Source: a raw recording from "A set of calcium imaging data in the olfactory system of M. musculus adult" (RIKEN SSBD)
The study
The authors use in vivo two-photon GCaMP imaging in the adult mouse olfactory system (sensory neurons, their terminals in glomeruli, and mitral/tufted cells) to compare activity during nasal airflow and during odors.

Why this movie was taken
It is one of repeated trials at several airflow rates (50, 100 and 200, probably mL/min) in field anterior3; this is rate 50, trial 2. It shows olfactory sensory neuron axon terminals in olfactory bulb glomeruli; the GCaMP variant is not recorded. Both panels show the same 509 x 509 µm field (1.99 µm per pixel). Left: fluorescence in gray, lightly smoothed. Right: dF/F against the mean of 0-9 s, blurred by 4 µm: black no change, red +12%, yellow +32%, white +60% or more, blue -10%, cyan -20%. There are 104 frames, 0.429 s apart (3-frame running mean), from 0.0 to 44.2 s of a 45 s recording. Stimulus times are not recorded; onset near 13 s is inferred from other trials, and the offset is unknown. Motion and bleaching are uncorrected. Sniffs cannot be resolved; fast flicker or banding may be aliasing. The recording was not selected for its content and may be uneventful.

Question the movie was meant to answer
Does fluorescence in these terminals change during nasal airflow at this rate and, if so, where and when?

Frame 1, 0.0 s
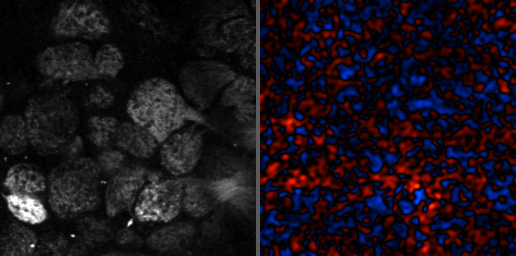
The axon terminals of olfactory sensory neurons fill this patch of olfactory bulb, packed into some twenty glomeruli roughly 50-120 µm across. From other work, each glomerulus collects axons from neurons scattered across the nasal epithelium that express the same odorant receptor, so it acts as one receptor channel, passing glutamate to mitral and tufted cells. Axons gather into bundles before they enter: one tapers into the large central glomerulus, and another fans out beside the lower glomeruli. The darker gaps probably hold unlabelled periglomerular cells and vessels.

When spikes invade the terminals, calcium enters and GCaMP brightens, so the signal reports presynaptic input. Many sensory neurons also respond to air pressure, apparently through the same cAMP cascade that odors use. The experiment asks whether airflow alone drives these terminals, and in which glomeruli; trace odor in the air would be an alternative cause.

For now the terminals appear to be at baseline. Resting brightness differs greatly between neighbours, with one small glomerulus at the lower left far brighter, which could reflect GCaMP expression, depth or tonic calcium. The dF/F map is a fine mosaic of small rises and falls that mostly ignores glomerular borders, so it is largely noise, and no glomerulus is clearly activated.

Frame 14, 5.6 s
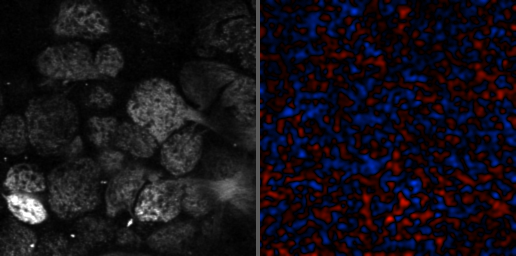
The terminals stay at baseline: over these 5.6 s no glomerulus builds a lasting calcium rise, and the pattern of bright and dim glomeruli is unchanged. This is before the inferred airflow onset, so spike-driven calcium entry appears steady, with extrusion keeping pace.

Small swings do pass through. Much of the field dips slightly around 1.7 to 2.6 s, and at 4.7 s a faint rise crosses both the glomerulus beside the brightest one and the axon fan far across the field, then is gone by 5.6 s. Each receptor channel should fluctuate within its own borders, but these changes run as bands across unrelated glomeruli and axon bundles. Breathing is a likely source, either through slight tissue movement or through sniff-locked input in many terminals, caught at different scan lines; the movie cannot separate the two. Any airflow response will have to outlast these flickers and fill whole glomeruli.

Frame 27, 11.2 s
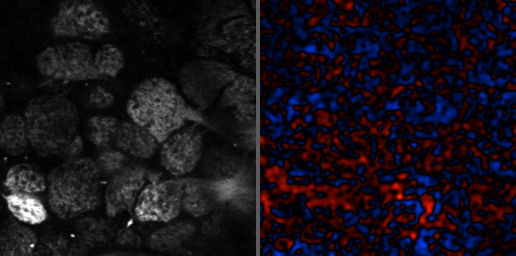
The terminals are still at rest, with no glomerulus holding a calcium rise through to 11.2 s, as expected before the inferred airflow onset. A weak, broad rise does spread across the middle of the field around 8.6 s, thins by 9.4 s and is largely gone by 10.3 s. It covers unrelated glomeruli and the dim gaps between them, so it fits a breathing-linked shift in focus or shared input better than activation of one receptor channel.

The glomerulus beside the brightest one is slightly more distinctive: it dips at 6.4-7.3 s and is faintly up at 11.2 s. This could be spontaneous or sniff-coupled input to that channel, but the late rise runs on into the large neighbouring glomerulus as a band, so I would not call it a response.

At 10.3-11.2 s the textured glomerulus near the axon fan shows rises and falls side by side, which points to small tissue displacement rather than calcium entry.

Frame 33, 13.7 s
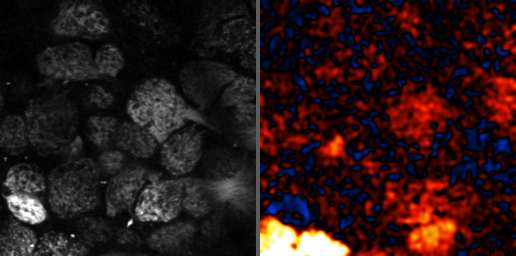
Sensory input has now reached the terminals: calcium rises in a subset of glomeruli, close to the inferred airflow onset. All are near baseline at 12.9 s. By 13.3 s two dim glomeruli below the brightest one are clearly up, and at 13.7 s they exceed about +60%, with the granular terminals of one now standing out in the fluorescence. The lowest glomerulus to the right of centre follows at roughly 20-30%, with weaker rises in the textured glomerulus above it, the large central one, one at the far edge and a small one beside the large left glomerulus. The running mean blurs onset and lower scan lines are read later, so this order may not be real.

Unlike the earlier bands, the strong rises fill whole glomeruli and stop at their borders, as expected when particular receptor channels fire and calcium enters their terminals. Pressure sensing or trace odor could both recruit such a subset. The brightest glomerulus dips slightly, perhaps through presynaptic inhibition, reduced tonic input or tissue shift.

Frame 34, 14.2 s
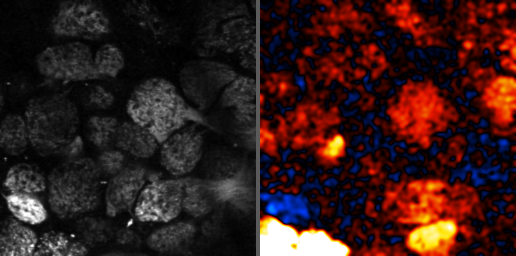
Calcium keeps building in the same receptor channels, so their sensory neurons are probably still firing and calcium entry still outpaces extrusion. The two lower-left glomeruli now sit beyond the top of the scale, so their peak cannot be read there. The lowest glomerulus right of centre and the small one beside the large left glomerulus climb to about 33%, the one at the far edge reaches about 20%, and the textured and large central glomeruli gain more modestly.

In the central glomerulus, the rise of about 12% fills the terminal tuft while its entering axon bundle barely changes, as expected if calcium enters mainly through presynaptic channels. Several neighbours, including the large glomerulus beside the brightest one, stay near baseline, so the recruitment is selective.

The brightest glomerulus falls further, to about -7%, and now across most of its area. That even loss favours reduced tonic calcium, perhaps GABA-B inhibition from periglomerular cells, over sideways motion; a focus shift remains possible.

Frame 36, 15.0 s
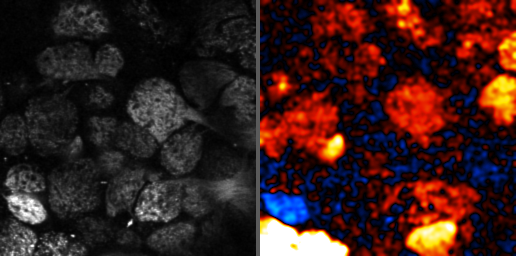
The response crests: calcium in most recruited terminals peaks together near 14.6 s and is already falling by 15.0 s, so extrusion is beginning to overtake entry. The lowest glomerulus right of centre slips from about 40% to 35%, the small one beside the large left glomerulus from 42% to 37%, and the central one from 15% to 12%, while the textured glomerulus loses about half of its 15% rise. The two lower-left glomeruli remain off scale on the dF/F map, but their fluorescence, which more than doubled, also peaks near 14.6 s.

Other channels lag. The far-edge glomerulus still climbs, to about 30%, with a second one just above it reaching roughly 20%. The large left glomerulus gains about 10%, and a small spot above it and a dim patch near the top strengthen to about 20%. These channels may be less sensitive to the stimulus or receive it later.

The brightest glomerulus keeps falling, slightly past -10%, while the one touching it above stays near baseline. That makes a general focus shift less likely, and reduced tonic calcium through suppressed input or presynaptic inhibition more so.

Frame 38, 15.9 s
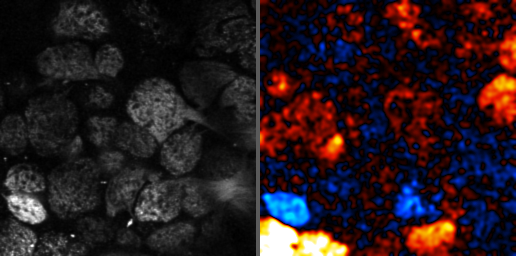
The decline now dominates: in nearly all recruited terminals, extrusion outpaces calcium entry. The right lower-left glomerulus comes back on scale at roughly 50%, while its neighbour stays off scale. The lowest glomerulus right of centre and the small one beside the large left glomerulus drop to about 20%, and the central glomerulus fades toward baseline. The far-edge glomerulus keeps more of its rise, so decay differs between channels. Reduced airflow drive, receptor-neuron adaptation or presynaptic inhibition could explain this. In other trials of this field with four times the flow, most of these channels stay raised for about ten seconds, so airflow is probably still on here and adaptation or inhibition is likelier than offset.

The textured glomerulus goes further, from a modest rise to roughly -5 to -10%, while the dimmer glomerulus beside it only returns near baseline. Inhibition after excitation is possible, but its earlier patchy swings keep tissue shift plausible. The brightest glomerulus deepens to about -16%, an even, lasting loss that still fits suppressed tonic calcium. Unresponsive glomeruli change by only about 1%, so these losses are not a field-wide dimming.

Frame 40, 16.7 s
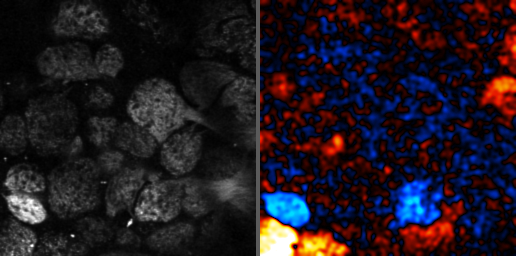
Calcium keeps clearing from the recruited terminals, while suppression in the textured glomerulus becomes a whole-channel event. Its loss spreads to about -10 to -15% across nearly the whole glomerulus and stops at its borders, with the dimmer glomerulus beside it near baseline or faintly up. That even spread weakens my earlier suspicion of tissue shift, and the tissue moves by less than about half a micron, so a real fall below resting calcium is favoured. Because this channel rose first, adaptation of its sensory neurons or delayed presynaptic inhibition could now be cutting its tonic, perhaps sniff-driven, input. The brightest glomerulus never rose before falling and now holds near -17%, so its suppression probably began differently.

The excited channels decay at their own rates. The lowest glomerulus right of centre falls to roughly 7% and the right lower-left one to about 26%, while its neighbour stays largely off scale. The large left and central glomeruli are back near baseline. The far-edge glomerulus now splits: its upper part keeps about 15% while its lower part is nearly at baseline, so it probably comprises two abutting glomeruli, and therefore two receptor channels.

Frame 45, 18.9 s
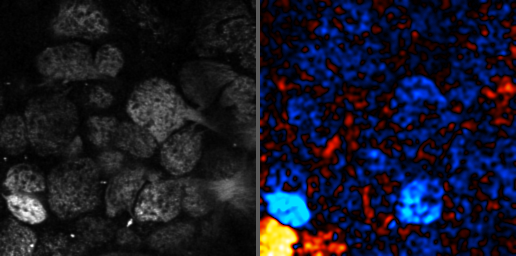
Excitation is draining from the recruited channels while suppression persists, so the terminals are moving from a net gain of calcium to a mix of lingering rises and sustained losses. The lower-left corner glomerulus finally comes back on scale, to about 45%, and its right neighbour has fallen to 12% and is levelling off. The upper far-edge glomerulus and the small one beside the large left glomerulus slip to about 5%, and the lowest one right of centre reaches baseline or slightly below. This gradual decline suggests that receptor firing is waning rather than stopping abruptly, though slow extrusion or indicator kinetics could contribute.

The brightest glomerulus deepens to about -20%, and the textured one holds near -12% across its whole terminal tuft. Because these losses do not recover as excitation fades, they probably reflect reduced sensory input or long-lasting presynaptic inhibition.

The central glomerulus and the one touching the brightest also dip by 3-4%, but unresponsive glomeruli dip by about 2% at the same time, so part of this is shared, probably through breathing or a small tissue shift.

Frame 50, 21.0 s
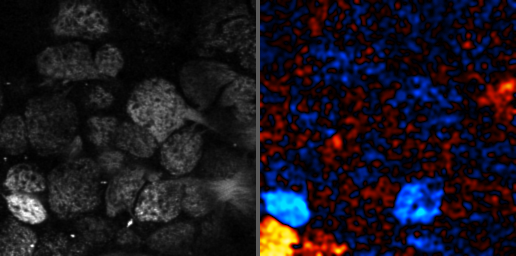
The terminals have settled into a slower phase in which some receptor channels keep a calcium surplus and others a deficit. The lower-left corner glomerulus slows its fall and levels off near 32%, and its right neighbour holds steady at about 10%. Such plateaus, well after the fast decline, suggest continued low-rate firing in those sensory neurons rather than calcium clearance alone. The upper far-edge glomerulus shrinks to a small patch averaging about 5% by 19.7 s, then regains about 8% by 21.0 s, which could be renewed input or part of a shared upswing.

That upswing is broad: a dip of about 3% over unresponsive glomeruli at 19.7 s gives way to near-baseline values by 21.0 s. The central glomerulus and its entering axons dip together, then largely recover, so bleaching cannot explain the dip; breathing-linked input or a focus change is likelier.

Suppression outlasts this swing. The brightest glomerulus remains near -18 to -20%, while the textured one recovers only slightly, to about -11%.

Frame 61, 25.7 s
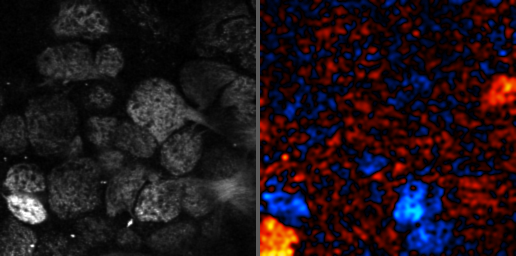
Several receptor channels change together near 24 s, as expected if the airflow ends then. The right lower-left glomerulus, which had held about 10-13% since 18 s, drops to baseline between 23.6 and 24.9 s, as if the remaining drive to its sensory neurons were removed. The brightest glomerulus leaves its plateau near -20% at about 24 s and regains calcium to roughly -7% by 25.7 s, so its long deficit was reversible, not bleaching, and probably lasted as long as the airflow. The offset was not recorded, but in four other trials of this field, at this rate and at two and four times it, the right lower-left glomerulus also falls most steeply at about 24 s. The early fall at 15-17 s was therefore probably adaptation or inhibition during continuing flow.

The textured glomerulus does not follow; it stays near -10%, which argues against a single shared inhibitory signal. The lowest glomerulus right of centre, excited earlier, reaches its deepest dip, about -8%, near 24.9 s. Reduced tonic firing after adaptation or delayed presynaptic inhibition could explain this.

The lower-left corner glomerulus keeps a surplus that shrinks slowly, to about 20%. The small glomerulus beside the large left one brightens to about 11% around 23 s, then fades to 4%. The upper far-edge glomerulus instead grows to about 13%, suggesting firing that outlasts the likely offset.

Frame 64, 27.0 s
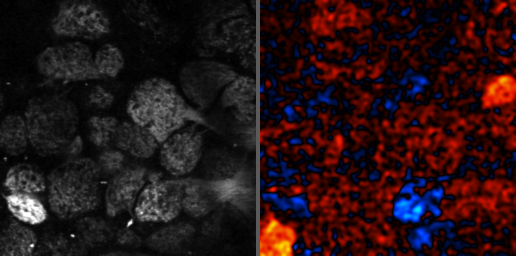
Suppressed channels are regaining calcium, but part of this recovery is probably shared by the whole field. The brightest glomerulus continues back toward baseline, from about -7% to -3%. The lowest glomerulus right of centre shrinks from a broad dip to a patch, while the textured one still holds about -12 to -14% in its core. Over the same 1.3 s, a faint rise of roughly 3-6% spreads through the large glomerulus beside the brightest one, the axon fan and the top glomerulus, much like the upswing near 21 s. Because it includes axons and unrelated channels, breathing-linked input or a focus change is likelier than new receptor-specific activation.

The lower-left corner glomerulus eases to about 18% and the upper far-edge one holds near 14%, consistent with continued low-rate firing in their sensory neurons. The small glomerulus beside the large left one rises again, to about 7%; its repeated returns hint at intermittent input, though the shared upswing contributes.

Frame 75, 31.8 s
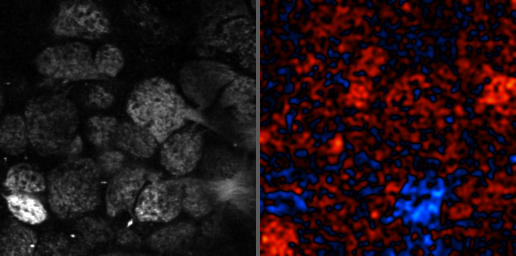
The terminals are drifting back toward rest, and the brightest glomerulus is now the first suppressed channel to recover. Across most of its area it returns from about -3% to within 1% of rest by 30 s; what remains is a thin dip along its inner upper edge, and the weak rise along its opposite edge points to a shift of a fraction of a micron rather than lasting suppression. The lower-left corner glomerulus loses about half its remaining surplus, from roughly 18% to 9%. The upper far-edge glomerulus holds near 14-15% until about 30 s, then slips to about 10%, so the low-rate firing I inferred in both receptor channels is probably waning.

The textured glomerulus remains the most persistent deficit. It deepens slightly by 29.2 s, becomes shallower and patchy around 30-31 s, then returns to about -8% across most of its tuft. Unresponsive tissue rises by about 3% at 30 s, so a shared, probably breathing-linked, swing rides on a lasting loss of input or presynaptic inhibition in this channel.

The small glomerulus beside the large left one stays near 7-10%. Two small ones above it rise faintly at 31.8 s, too briefly to call renewed activation.

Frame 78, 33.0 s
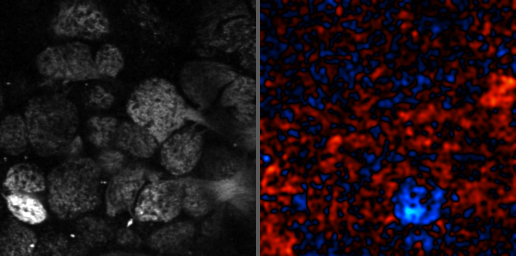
The two suppressed receptor channels now separate clearly: the brightest glomerulus is back at resting calcium while the textured one stays in deficit. The dip along the upper part of the brightest glomerulus shrinks to a patch at its edge by 33.0 s, so its tonic input is restored or its inhibition released. The textured glomerulus averages about -7%, and its lower part deepens slightly to about -12%, with the loss still ending at its borders. Because they differ here, the shared swing I inferred at 30-31 s can explain only part of the textured glomerulus's behavior. Channel-specific loss of sensory input or local presynaptic inhibition better explains its lasting deficit.

The upper far-edge glomerulus keeps about 10% and the lower-left corner one roughly 7%, consistent with weak residual firing. The two small glomeruli that rose at 31.8 s fade back toward baseline within about a second, so they were not renewed activation.

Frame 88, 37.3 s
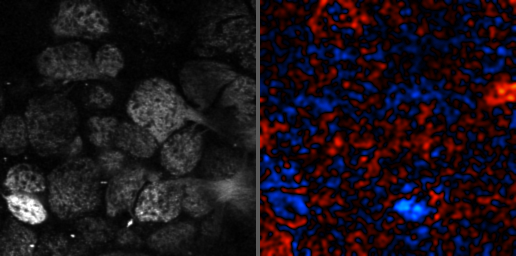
The textured glomerulus regains calcium over most of its tuft, while the brightest one stays within about 4% of rest. In the textured glomerulus the upper terminals recover to baseline by about 36 s, leaving a lower patch near -8 to -13%. One receptor channel should lose input fairly evenly, so the uneven recovery suggests locally lingering inhibition or a small tissue shift across its bright, granular terminals. This makes displacement more plausible for the residue than for the earlier whole-glomerulus loss.

The brightest glomerulus dips faintly from its inner edge after about 34 s, to an average of about -4% by 37.3 s, while thin rises line its opposite lower edge and the rim of the glomerulus above. Loss on one edge with gain on the other fits displacement of a fraction of a micron better than renewed suppression. A faint late dip also touches the central glomerulus and other unrelated ones, so a shared, perhaps breathing-linked, change adds to it at the end.

The upper far-edge glomerulus keeps about 10-13%, which suggests that its sensory neurons are still firing weakly; the waning I inferred has stalled.

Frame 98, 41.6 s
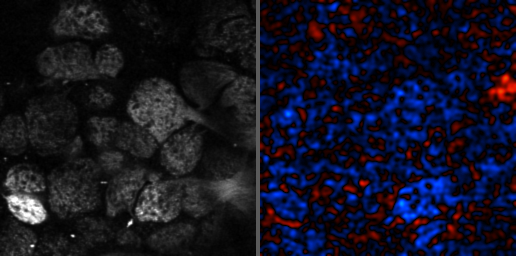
Most receptor channels now lie close to rest, and what moves their terminals is mainly a shared swing rather than selective input. A faint rise of about 1-2% spreads over the middle and lower field at 39.5 s, then gives way by 41.6 s to a broad dip of about 2-4% that includes the central glomerulus, unrelated neighbours and the axon fan. Breathing-linked input or a focus change fits this better than simultaneous inhibition of many channels, and slow bleaching could not produce the preceding rise.

The two formerly suppressed channels ride on this swing. The brightest glomerulus is at rest near 39.5 s and about -4% at 41.6 s. The textured one is shallowest near 39.5 s, then its loss spreads back over its tuft at about -5%, so its renewed breadth is not clear evidence of fresh suppression.

The lower-left corner glomerulus loses its last few percent of surplus, suggesting its residual firing has ended. Only the upper far-edge glomerulus stays excited, at about 11% around 38-39.5 s and still near 7% during the dip, so its sensory neurons probably keep firing weakly.

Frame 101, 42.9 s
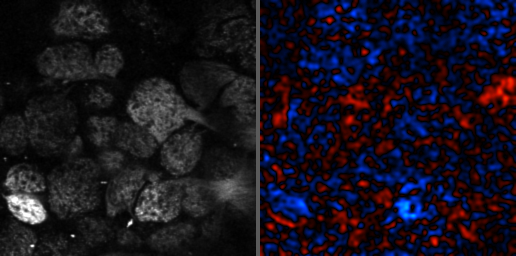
The shared dip lifts within about a second, leaving only small differences from rest. The central glomerulus and its neighbours climb from about -3% toward baseline by 42.9 s, while the uppermost glomeruli stay slightly low. So quick a reversal across unrelated channels supports breathing-linked input or a focus shift, and rules out bleaching as the main cause of that dip.

In the textured glomerulus, the upper terminals recover with the field, but the lower core stays near -10%, so part of its renewed breadth was indeed shared. That uneven residue could be local presynaptic inhibition or slight displacement of granular terminals. The brightest glomerulus stays about 4-5% low, but a thin rise still lines its opposite lower edge, so a slight tissue shift explains this at least as well as a channel-specific deficit.

The upper far-edge glomerulus keeps about 7% throughout, consistent with weak continued firing. Faint rises near the small glomerulus above the large left one arrive with the upswing and are too weak to call activation.

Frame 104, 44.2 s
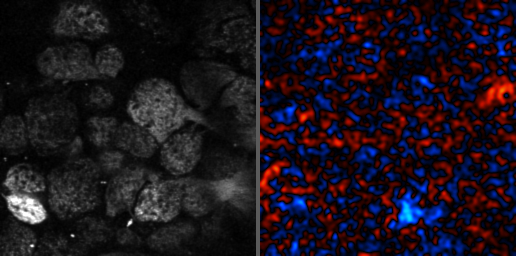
The terminals end the recording mostly near resting calcium, though slight tissue displacement now clouds the remaining differences. In the brightest glomerulus, the faint loss shrinks to a patch at its inner upper edge, averaging only about -2% overall, while a crescent strengthens along the outer rim of the glomerulus above. Receptor-specific calcium entry should fill the tuft rather than trace its rim, so a shift of a fraction of a micron is likelier.

The textured glomerulus keeps about -10% in its lower core, while its upper terminals and dimmer neighbour are at baseline. So confined a residue could be local inhibition or displacement. The upper far-edge glomerulus still averages about 8%, consistent with weak continued firing.

Overall, selective activation near 13 s is the firmest sign of an airflow response, and the joint changes near 24 s mark its probable end; trace odor remains possible.

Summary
Each glomerulus pools the axon terminals of sensory neurons that, from other work, share one odorant receptor. Spikes let calcium into the terminals, and GCaMP reports this presynaptic input. From 0 to 12.9 s the terminals stayed near rest, with only weak swings across unrelated glomeruli, probably breathing-linked. At 13.3-13.7 s calcium rose in a subset of glomeruli, and most peaked together near 14.6 s. The two lower-left ones exceeded +60%, others gained about 10-40%, and several neighbours barely changed. From 15 s most recruited terminals lost calcium, each channel at its own rate, some to baseline by 17-19 s. The brightest glomerulus fell from 13.7 s to about -20%; the textured one rose first, then stayed below baseline from 15.9 s. Near 24 s several channels changed together: the right lower-left glomerulus lost its last 10-13% within about a second, and the brightest one began a recovery that was nearly complete by 27-30 s. The lower-left corner glomerulus kept a shrinking surplus until about 40 s, and the upper far-edge one held roughly 8-15% to the end. Input therefore became a mosaic of transient excitation, lasting excitation and suppression. Late tissue displacement blurs small differences.

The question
Yes, with limits on cause. Glomeruli are near baseline at 12.9 s, and selected ones rise at 13.3-13.7 s and are strong at 14.2-14.6 s, filling whole glomeruli and respecting their borders. The strongest rises are in the two lower-left glomeruli, with others in the lowest one right of centre, the small one beside the large left glomerulus, and the far-edge and central ones. Suppression shows best at 21.0 s. The joint changes near 24 s suggest that airflow lasted about ten seconds. Two other trials at this rate repeat nearly the same map, with the same onset and the same changes near 24 s; at two and four times the rate, overlapping channels respond and several stay excited until about 24 s. The response is therefore locked to the stimulus. From other work, airflow alone drives about half of glomeruli at this input stage [PMC13116878], but no control here excludes trace odor, and the stimulus times are still inferred. Changes below about 5% overlap with shared swings and tissue shift.

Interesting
First, the brightest glomerulus is suppressed for about as long as the airflow probably lasts, without rising first, and recurs in every trial compared. Its brightness may include tonic, sniff-driven calcium that can be reduced. I am fairly sure that the 14-26 s loss is real, because tissue shift is far too small to produce it, but less sure of the cause. Naris occlusion should lower its resting signal if input is tonic; GABA-B and dopamine D2 antagonists would test presynaptic inhibition, which both receptors exert on these terminals [PMC7304284].

Second, the textured glomerulus rises and then falls below baseline by 16 s, and the lowest one right of centre does so more weakly, deepest near 25 s. Both patterns repeat in the other trials at this rate. With four times the flow, both channels stay excited until about 24 s and then undershoot, so stronger drive delays the reversal. Adaptation or delayed inhibition could explain this; airflow steps of varied length, motion correction and the same antagonists would help.

Third, the upper far-edge glomerulus stays elevated to the end, about 20 s past the probable offset, while the lower part of the same cluster returns to baseline by about 17 s. The two parts probably belong to different glomeruli. The persistent one sags near 19-20 s and then regrows, so slow adaptation alone does not fit; lingering odor or prolonged firing after stimulation could. I am fairly sure it persists, but not why. Filtered air, a recorded offset and graded flow rates would separate these.

